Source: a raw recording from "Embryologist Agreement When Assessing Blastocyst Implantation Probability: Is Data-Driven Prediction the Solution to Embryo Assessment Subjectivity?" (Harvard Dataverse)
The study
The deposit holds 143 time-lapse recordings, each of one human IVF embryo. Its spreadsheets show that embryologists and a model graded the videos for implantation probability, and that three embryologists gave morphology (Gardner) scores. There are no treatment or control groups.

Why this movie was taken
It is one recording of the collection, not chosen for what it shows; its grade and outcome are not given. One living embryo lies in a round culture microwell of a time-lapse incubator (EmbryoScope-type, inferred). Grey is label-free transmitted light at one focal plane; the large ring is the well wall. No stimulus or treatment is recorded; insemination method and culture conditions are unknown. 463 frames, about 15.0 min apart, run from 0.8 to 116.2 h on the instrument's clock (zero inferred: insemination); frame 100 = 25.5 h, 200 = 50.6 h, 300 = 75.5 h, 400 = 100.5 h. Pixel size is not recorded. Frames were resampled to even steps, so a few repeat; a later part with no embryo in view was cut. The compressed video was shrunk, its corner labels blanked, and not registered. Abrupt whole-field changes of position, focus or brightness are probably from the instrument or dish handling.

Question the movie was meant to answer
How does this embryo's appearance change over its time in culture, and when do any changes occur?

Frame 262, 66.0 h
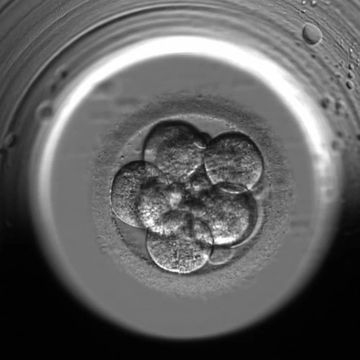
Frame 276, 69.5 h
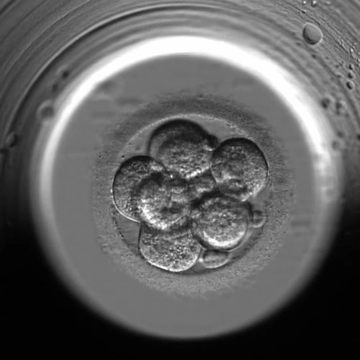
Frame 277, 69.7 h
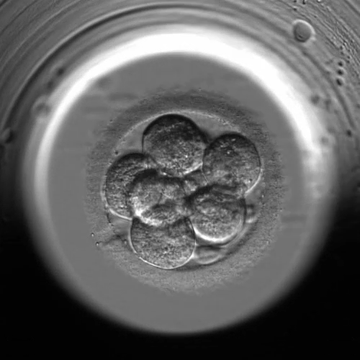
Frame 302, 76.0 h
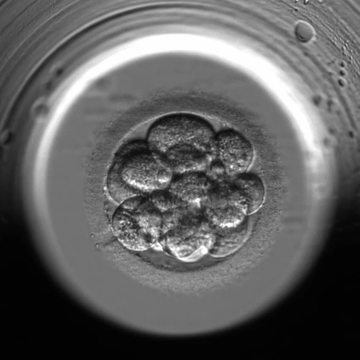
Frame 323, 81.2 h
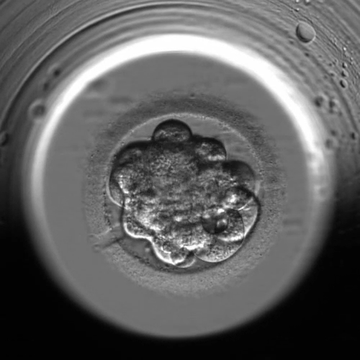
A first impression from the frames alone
A straight channel crosses the zona within one frame interval, together with a dish jump. Seen: the zona is unbroken at 69.5 h and carries a narrow straight channel with tiny beads at its outer mouth at 69.7 h, when well and embryo shift together. It persists, and tissue later leaves through it. Established: clinics open the zona on day 3 so that trophectoderm herniates for biopsy (PMC11854799, PMC9883889). Inference: a deliberate opening, probably by laser, not recorded in the background. It matters because expansion, herniation and collapse in such recordings are then not those of an intact embryo, which could influence graders and models.

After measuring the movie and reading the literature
Hole drilled through embryo's shell on day 3
Between two pictures about 15 minutes apart on day 3, just as the dish moved, a straight hole about 10 micrometres wide appeared in this embryo's shell and cell material later came out through it, as after a routine clinic laser opening; one of three other recordings opened shows the same sequence.

Three tests could not be run: no procedure record, no other focal planes, and the source paper could not be read. What follows separates what is seen from what is inferred.

Seen. At 69.5 h this cleavage-stage embryo lies inside an unbroken shell, the zona. In the next frame, 69.7 h, a straight channel crosses the full thickness of the zona beside a gap between cells. The aligned patch never matched the later channel above 0.50 beforehand, matches it at 0.98 at once, and stays at 0.81 or more over frames 285-346. The same frame has the movie's largest shift, 8.8 px. A smaller shift at frame 188 left no channel, so movement alone does not make one. The channel is about 10 um wide if the egg measured 110 um. No visible cell is lost. At about 87.5 h the morula pushes material into it, and a larger piece herniates near the end.

Against a simple reading, focus also changed at 69.7 h, and the beads at the outer mouth are probably old: their positions agree within about a pixel before and after. Could the channel be old too? When focus later comes nearly back (debris match 0.97, granules 0.69), the channel remains strong. The return is not exact, so about 3% is left for this rival. Averaging and resampling are not the source, because the channel is plain in single frames and cells pass through it.

Count. The sequence of dish jump, new channel and later herniation occurs in 2 of 4 movies. BVHL_980 shows it at about 73.3 h, with no earlier mark at the site. Its match later drops to 0.46 as cells move in the patch, but the channel stays visible. LPGR_486 and TWCJ_1446 show no jump above 1 px through frame 400 and no channel in the frames viewed. My automatic detectors were not specific, and both embryos later have blebs outside the zona, so an out-of-focus hole there is not excluded.

Inferred. Clinic staff opened the zona, probably with a laser. The nearest paper opened, PMC9883889, did this on day 3 to all its EmbryoScope embryos and warned that zona thinning and diameter then cannot time expansion. The event is thus ordinary. What remains is a caution about data: at least 2 of 4 recordings viewed come from opened embryos and the accessible record does not say so. Any effect on grades is untested.

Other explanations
1. An older channel (for example an injection track) revealed by refocusing. For: focus changed, and granules already lay at the mouth. Against: with focus nearly back (debris match 0.97) the channel stays strong; BVHL_980 has no earlier mark at its site. The return of focus is not exact. About 3%.
2. Compression, resampling, excerpting or display scaling. Against: resampling can repeat or skip frames but cannot draw a structure; it is plain in single unaveraged frames, lasts many hours, cells pass through it, and it recurs in a movie where every source frame is kept. Under 1%.
3. Spontaneous rupture or embryo-driven hatching. Against: cleavage-stage embryo without a cavity, parallel walls, coincidence with a jump. Under 1%.
4. Acid or mechanical opening. Fits the timing; parallel walls favour laser (inference). About 10% of the opening hypothesis.
5. Cleavage-stage biopsy with a cell removed. Against: same visible blastomeres, narrow hole; cells hidden at this focal plane cannot be counted. About 2%.

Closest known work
PMC9883889 (opened, passages read): nearest. EmbryoScope embryos, images every 15 min, all opened by laser on day 3 for trophectoderm biopsy; states that zona thinning and diameter could then not mark expansion, so herniation was used. Same: procedure, day, instrument type, caution about staging. Differs: opening declared and applied to all embryos.
PMC11854799 (opened, passages read): review; day 3 openings 5 um, 6-9 um, up to 25-30 um, herniation biopsied on day 5 or 6. Same kind of opening; no such recording described in the passages read.
PMC9271933 (opened, passages read): about 10 um laser openings, perpendicular to the zona, farthest from the blastomeres. Same geometry; done on day 4, droplet culture.
PMC10002983 (opened, passages read): embryo-grading model in biopsy cycles whose protocol has no day 3 drilling; contrast case.
PMC10543824, PMC3606362 (abstracts only): 10 um openings in day 4 human embryos; 10 or 20 um in mouse morulae.
Left as new: only that 2 of the 4 recordings viewed in this deposit carry an opening the accessible record does not mention.

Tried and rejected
Two automatic searches for a sudden zona change failed as detectors. The angular scan did not list frame 277 or 290. The persistent-change scan ranked 277 first in the main movie but its largest patch lay elsewhere (refocusing), ranked BVHL_980's channel frame (290) only second (116 px against 126 px at 335), and gave 141 px at frame 285 of TWCJ_1446, which by eye is blastomeres dividing and moving with no channel. Absence in LPGR_486 and TWCJ_1446 therefore rests on inspection of selected frames and on the lack of dish jumps. Late blebs outside the zona in both mean an out-of-focus opening or injection track there is not excluded. The reading of the mouth beads as new was rejected.

